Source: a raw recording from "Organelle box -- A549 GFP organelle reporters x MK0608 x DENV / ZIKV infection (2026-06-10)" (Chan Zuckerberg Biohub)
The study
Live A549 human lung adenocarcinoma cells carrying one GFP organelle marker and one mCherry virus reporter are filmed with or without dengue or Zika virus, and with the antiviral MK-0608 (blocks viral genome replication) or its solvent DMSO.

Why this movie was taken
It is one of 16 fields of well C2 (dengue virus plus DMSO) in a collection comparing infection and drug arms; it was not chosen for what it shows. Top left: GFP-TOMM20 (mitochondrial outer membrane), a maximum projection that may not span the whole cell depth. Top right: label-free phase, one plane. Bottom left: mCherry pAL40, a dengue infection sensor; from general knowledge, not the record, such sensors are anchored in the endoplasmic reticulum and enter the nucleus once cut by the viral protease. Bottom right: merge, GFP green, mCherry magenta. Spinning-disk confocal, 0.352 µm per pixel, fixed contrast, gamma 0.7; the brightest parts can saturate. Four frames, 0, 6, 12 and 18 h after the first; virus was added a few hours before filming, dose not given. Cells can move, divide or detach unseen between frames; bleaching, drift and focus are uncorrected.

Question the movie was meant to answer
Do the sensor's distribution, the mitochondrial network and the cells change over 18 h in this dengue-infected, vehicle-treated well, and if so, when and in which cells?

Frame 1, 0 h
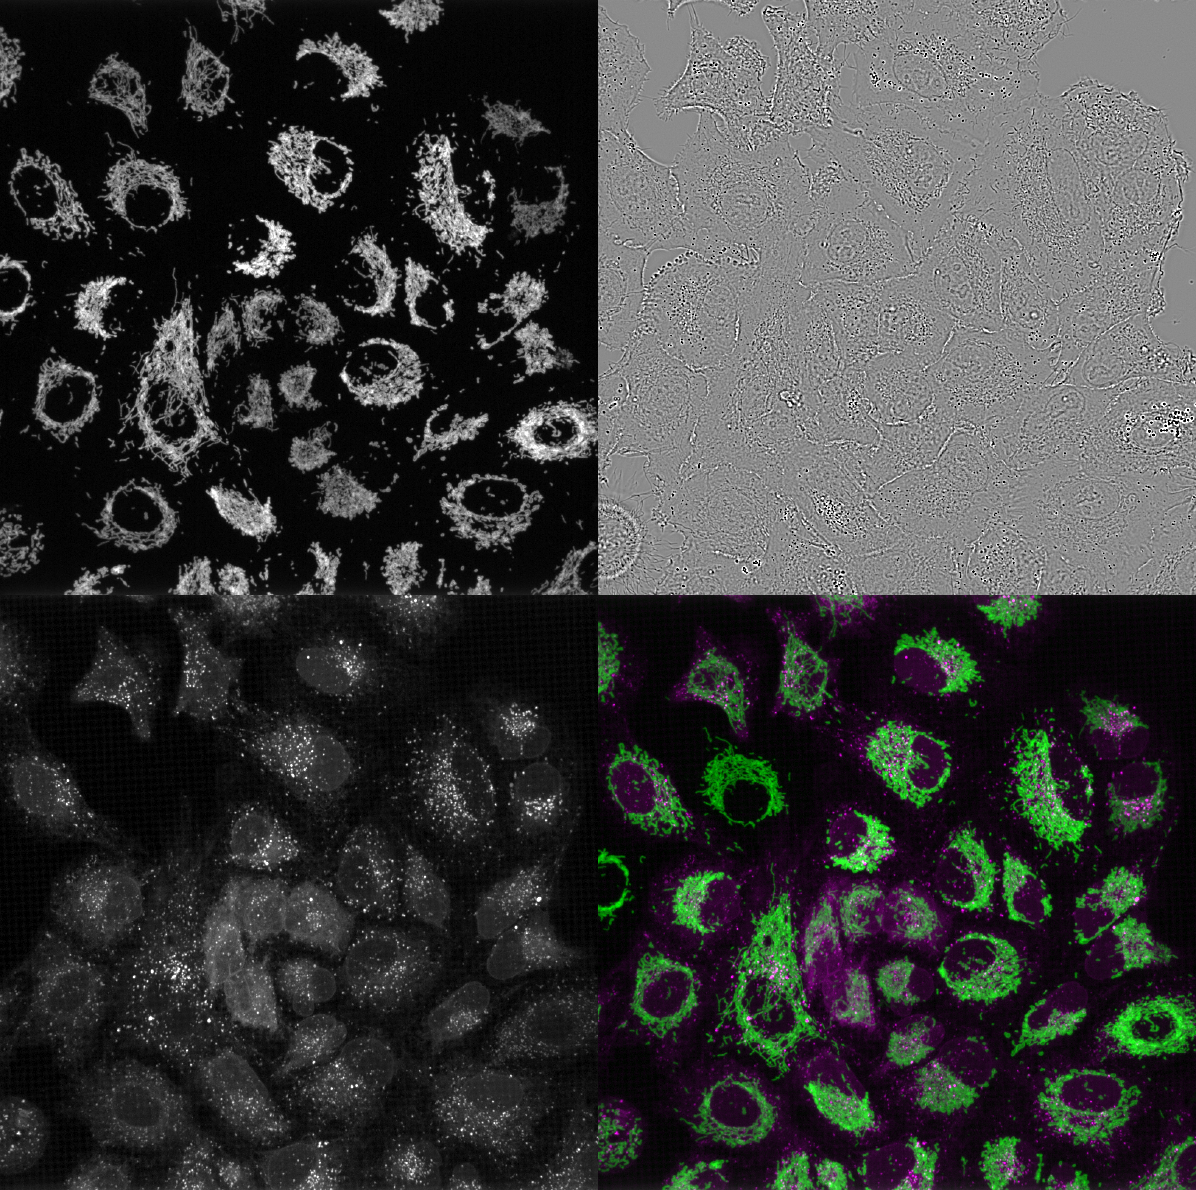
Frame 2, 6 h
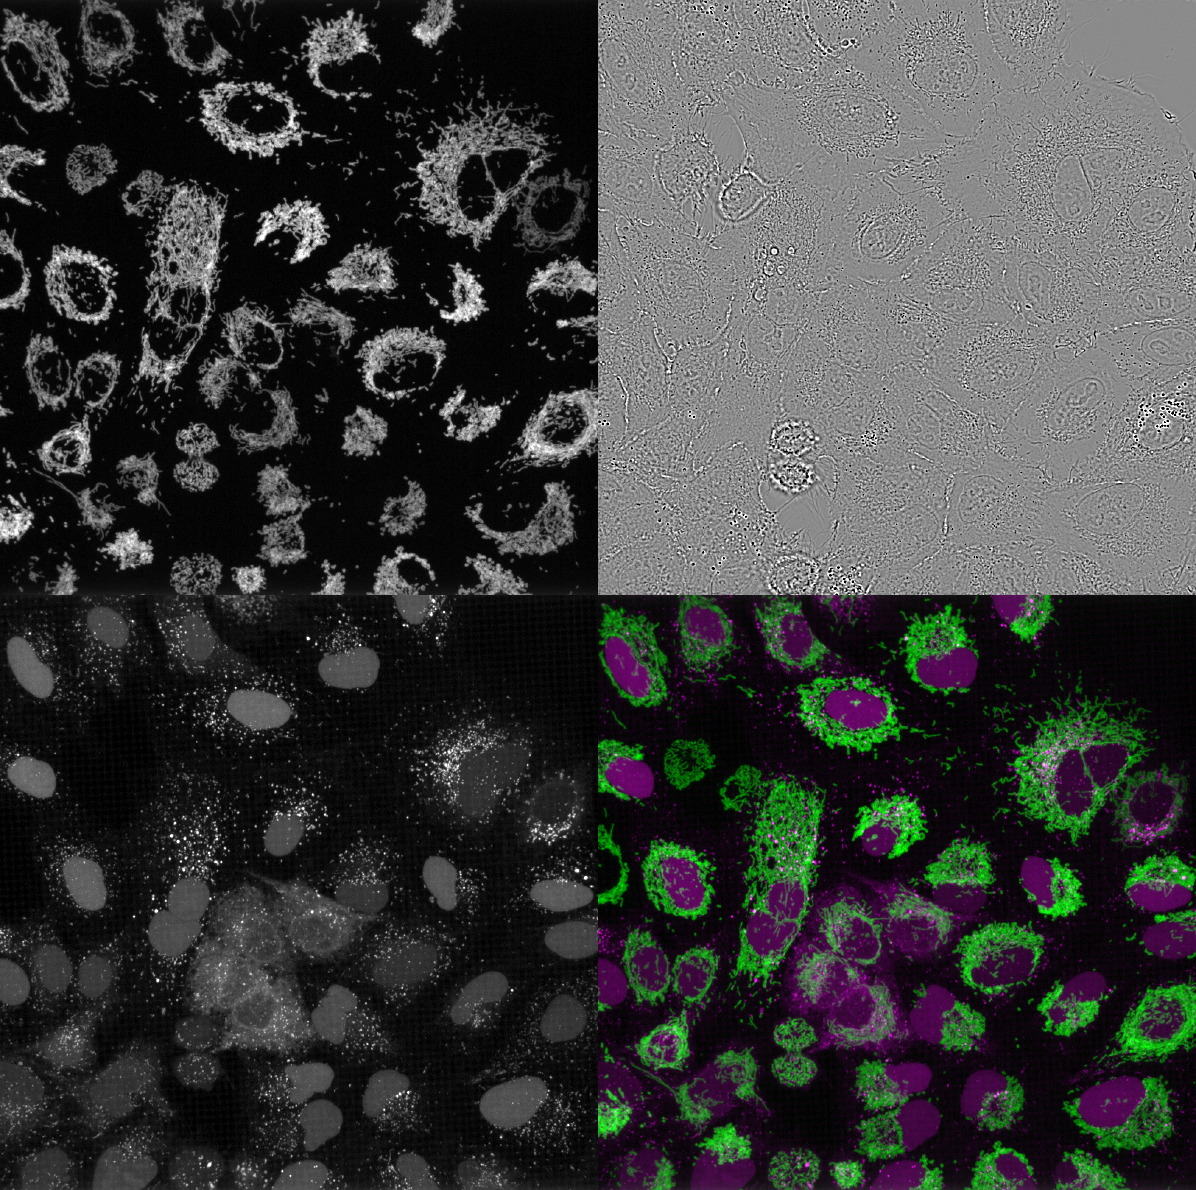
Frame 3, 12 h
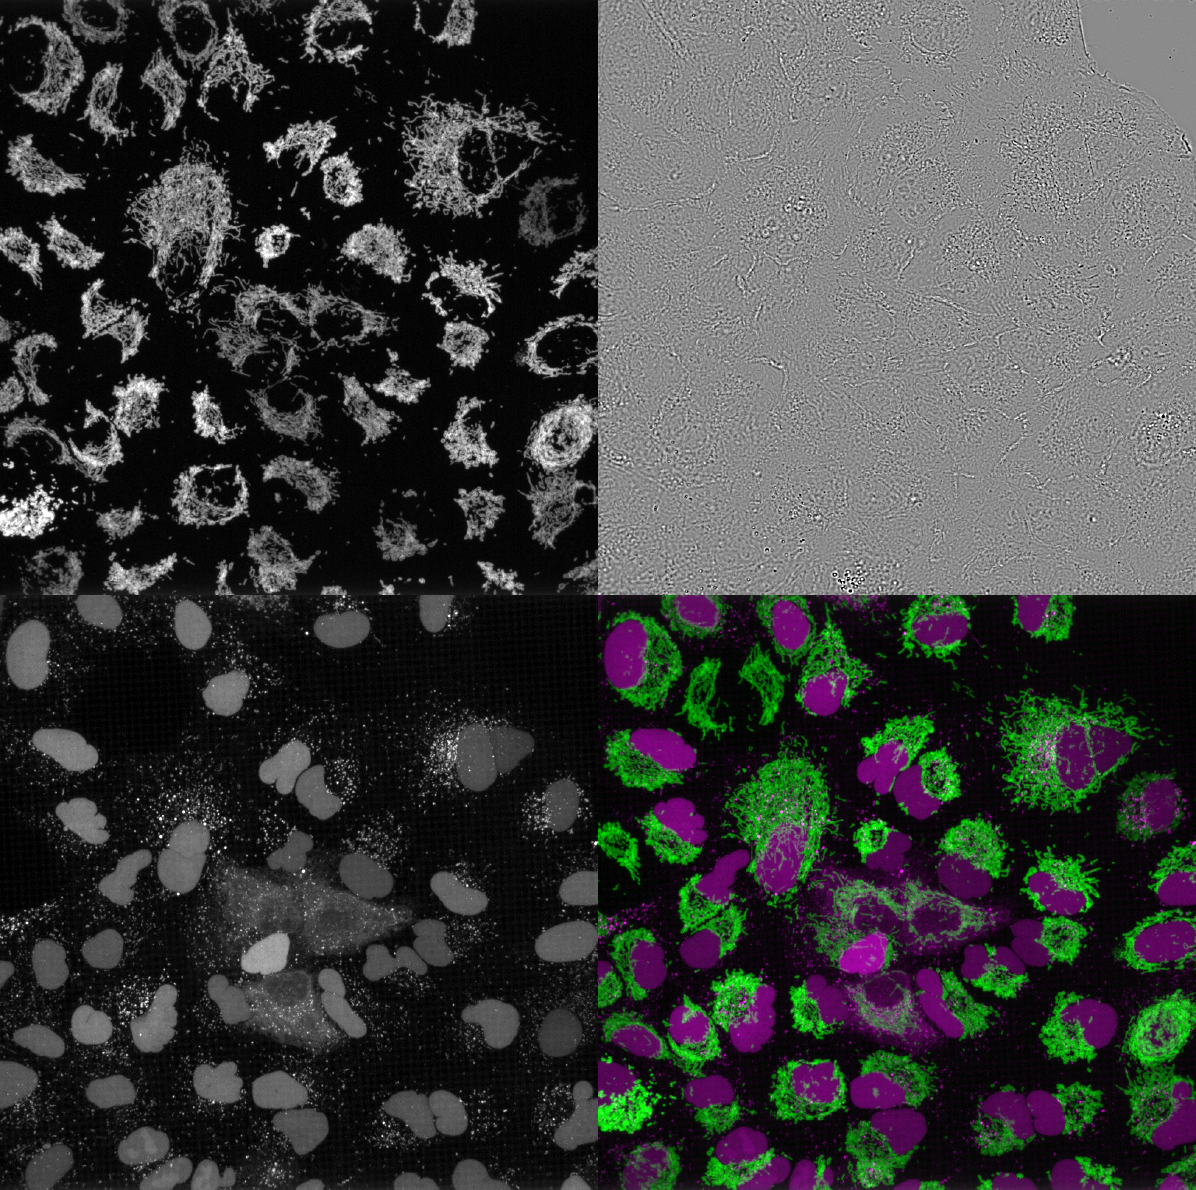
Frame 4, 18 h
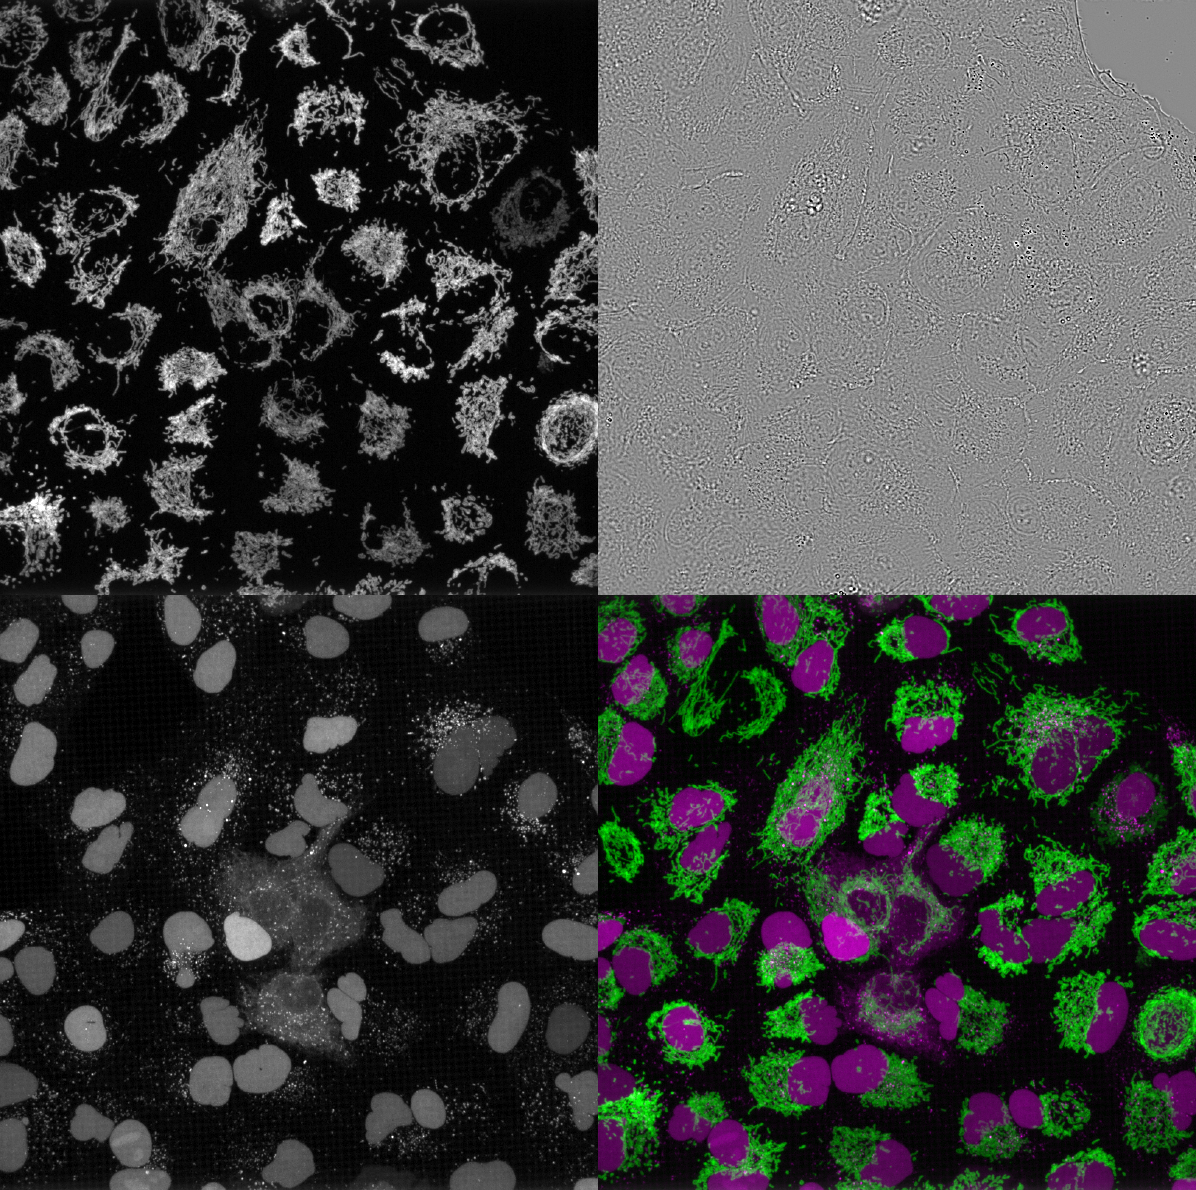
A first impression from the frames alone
A contiguous group of cells keeps uncleaved-looking sensor while the surrounding layer converts. At 18 h about three adjoining cells still hold reticular pAL40 around nuclei no brighter than the cytoplasm, twelve hours after most neighbours filled their nuclei. Scattered chance escape from infection would not favour contiguous cells that share dim TOMM20 and strong sensor. A clone that resists entry or replication, local antiviral signalling, or sensor expression that outruns or escapes the protease could each explain it. Another field of this well reportedly also has grouped holdouts.

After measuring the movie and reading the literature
Three neighbouring cells keep their infection sensor unswitched
In one field of a dengue-infected well where almost every cell's infection sensor had moved into the nucleus by 12-18 hours, three of four look-alike neighbouring cells kept it outside while the fourth switched; why is untested, and three other fields showed no such patch.

The tests that would settle this were not available: no viral stain, no lineage, no filming past 18 h, and only 4 of the 16 fields. The one repeat test came out against it: none of three other fields of the well shows such a patch.

The observation itself stands. At 18 h about 3 of 45-53 cells keep a reticular sensor outside the nucleus, and all three belong to a four-cell patch already distinct at 0 h. Their nucleus/cytoplasm ratios were 0.58-0.75 at 12 h and 0.67-0.84 at 18 h, close to 0.72-0.73 at the start. They creep up 0.03-0.09 over the last interval, so a slow start is possible. The three lie 24 µm apart on average, against about 100 µm for random triplets, p about 0.002-0.004; the test is post hoc on one patch. My automatic detector misread the patch as converted, so neighbours' conversion rests on the images.

The first reader missed the fourth cell. Between 6 and 12 h the cell lying among the others fills its nucleus (0.82 to 5.6) and becomes the brightest nucleus in the field. Its identity across that gap is inferred from position. If the four are kin, the family is not fully resistant; and abundant sensor does not by itself prevent conversion. Other fields have even brighter cells at 0 h and no such patch. Dim TOMM20 is only a tendency: one holdout was mid-range at 12 h, and non-patch cells at 0 h are as dim.

In C_2_9, the one cell followed in a cytoplasmic-sensor group had a filled nucleus at 12 h and soluble-looking sensor at 18 h: a different state. The rest of that group was not followed. By eye, the uninfected field keeps sensor outside nuclei and the MK-0608 field converts late.

Projection adds overlying light to a nucleus but cannot hide a filled one; gamma was undone, and the converted nucleus is unsaturated. Six-hour gaps could hide brief events.

The best account is no or late productive infection in these three cells (about 55%), cause untested. A refractory clone is about 15%, chance 13%, protease escape 8%, local signalling 5%. Kinship and absence of virus are inferences.

There is no source paper. The nearest opened is FlavER (PMC9640912), which has the sensor principle and timing; stalled infections are known for picornaviruses (PMC10627821). I found no report of clustered dengue holdouts, but the last search was refused. What is left as new is one patch with an internal converter: modest interest.

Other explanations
- Clone refractory to entry or replication, about 15%. For: shared phenotype and clustering. Against: A, much like the others at 0-6 h, converts to the field's brightest nucleus. Survives if A is unrelated or resistance is partial. Kinship untested.
- Chance, about 13%. For: post hoc, one patch in four fields. Against: p about 0.002-0.004 with those caveats.
- Sensor excess outrunning or escaping the protease, about 8%. For: sensor maxima at 0 h rank 1, 2, 3 and 9 of 47. Against: A, equally high, fills its nucleus and its cytoplasm reading falls (215 to 92; the ROI may include a neighbour); fields with higher maxima (251, 308) show no such patch; bright cells in C_2_9 and D_2_1 seem by eye to give the brightest nuclei.
- Local antiviral signalling, about 5%. Against: A, amid the holdouts, and the surrounding cells convert. Not tested, and not excluded.
- Converted then released sensor, about 2%. Against: B-D show no filled nucleus in any frame and keep a reticular pattern; 6 h gaps allow an unseen event.
- Imaging artefact, about 2%. Neighbours convert in the same frames; projection, gamma and resizing would not remove a filled nucleus.

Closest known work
Nearest opened: PMC9640912 (FlavER; passages read). Same: ER-anchored, NS2B3-cleaved reporter entering the nucleus in live dengue infection, onset about 8 h and half-maximum about 14 h after infection; mock cells show no increase. Differs: U2OS, and no analysis of clustered non-converters in the passages read. Left as new: one patch in which 3 of 4 cells hold out and one converts.

- PMC10627821 (EMCV VIRIM; passages read). Same: single-cell differences, with about 15% of infections stalling at the incoming genome (about 20% for CVB3); cites sister-cell divergence in antiviral response, which weakens kinship as a cause. Differs: picornavirus in HeLa, no spatial patch.
- PMC12336820 (passages read). Protease reporter kinetics in live cells; nothing on holdout cells in those passages.
- PMC6039982 (abstract only). Correlated toxin responses in A549 pedigrees; not virus.
- PMC9682998 (abstract only). Interferon protects A549 bystanders; other viruses.

The last search, on dengue and cell context, was refused, so that literature was not fully covered.

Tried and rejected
- The automatic nuclear detector called objects 'converted' in early and uninfected frames and called the two objects on the holdout patch converted (5.9 and 8.5). It fails on a case that can be seen, so it is not used to count conversion.
- The first TOMM20 ranking had spurious seeds and was redone (then 33); some remain, so ranks are approximate.
- The first 18 h cytoplasm ROI for the C_2_9 cell fell outside the cell; re-measured, with two of four new ROIs also outside.
- 'Grouped holdouts in another field' as the same event: not supported by the one cell followed; other members untested.
- Uninfected ratios were planned but not measured.
- Folders other6 and other10 were in the sandbox without my opening them; a check printed their histograms, and I used nothing from them.

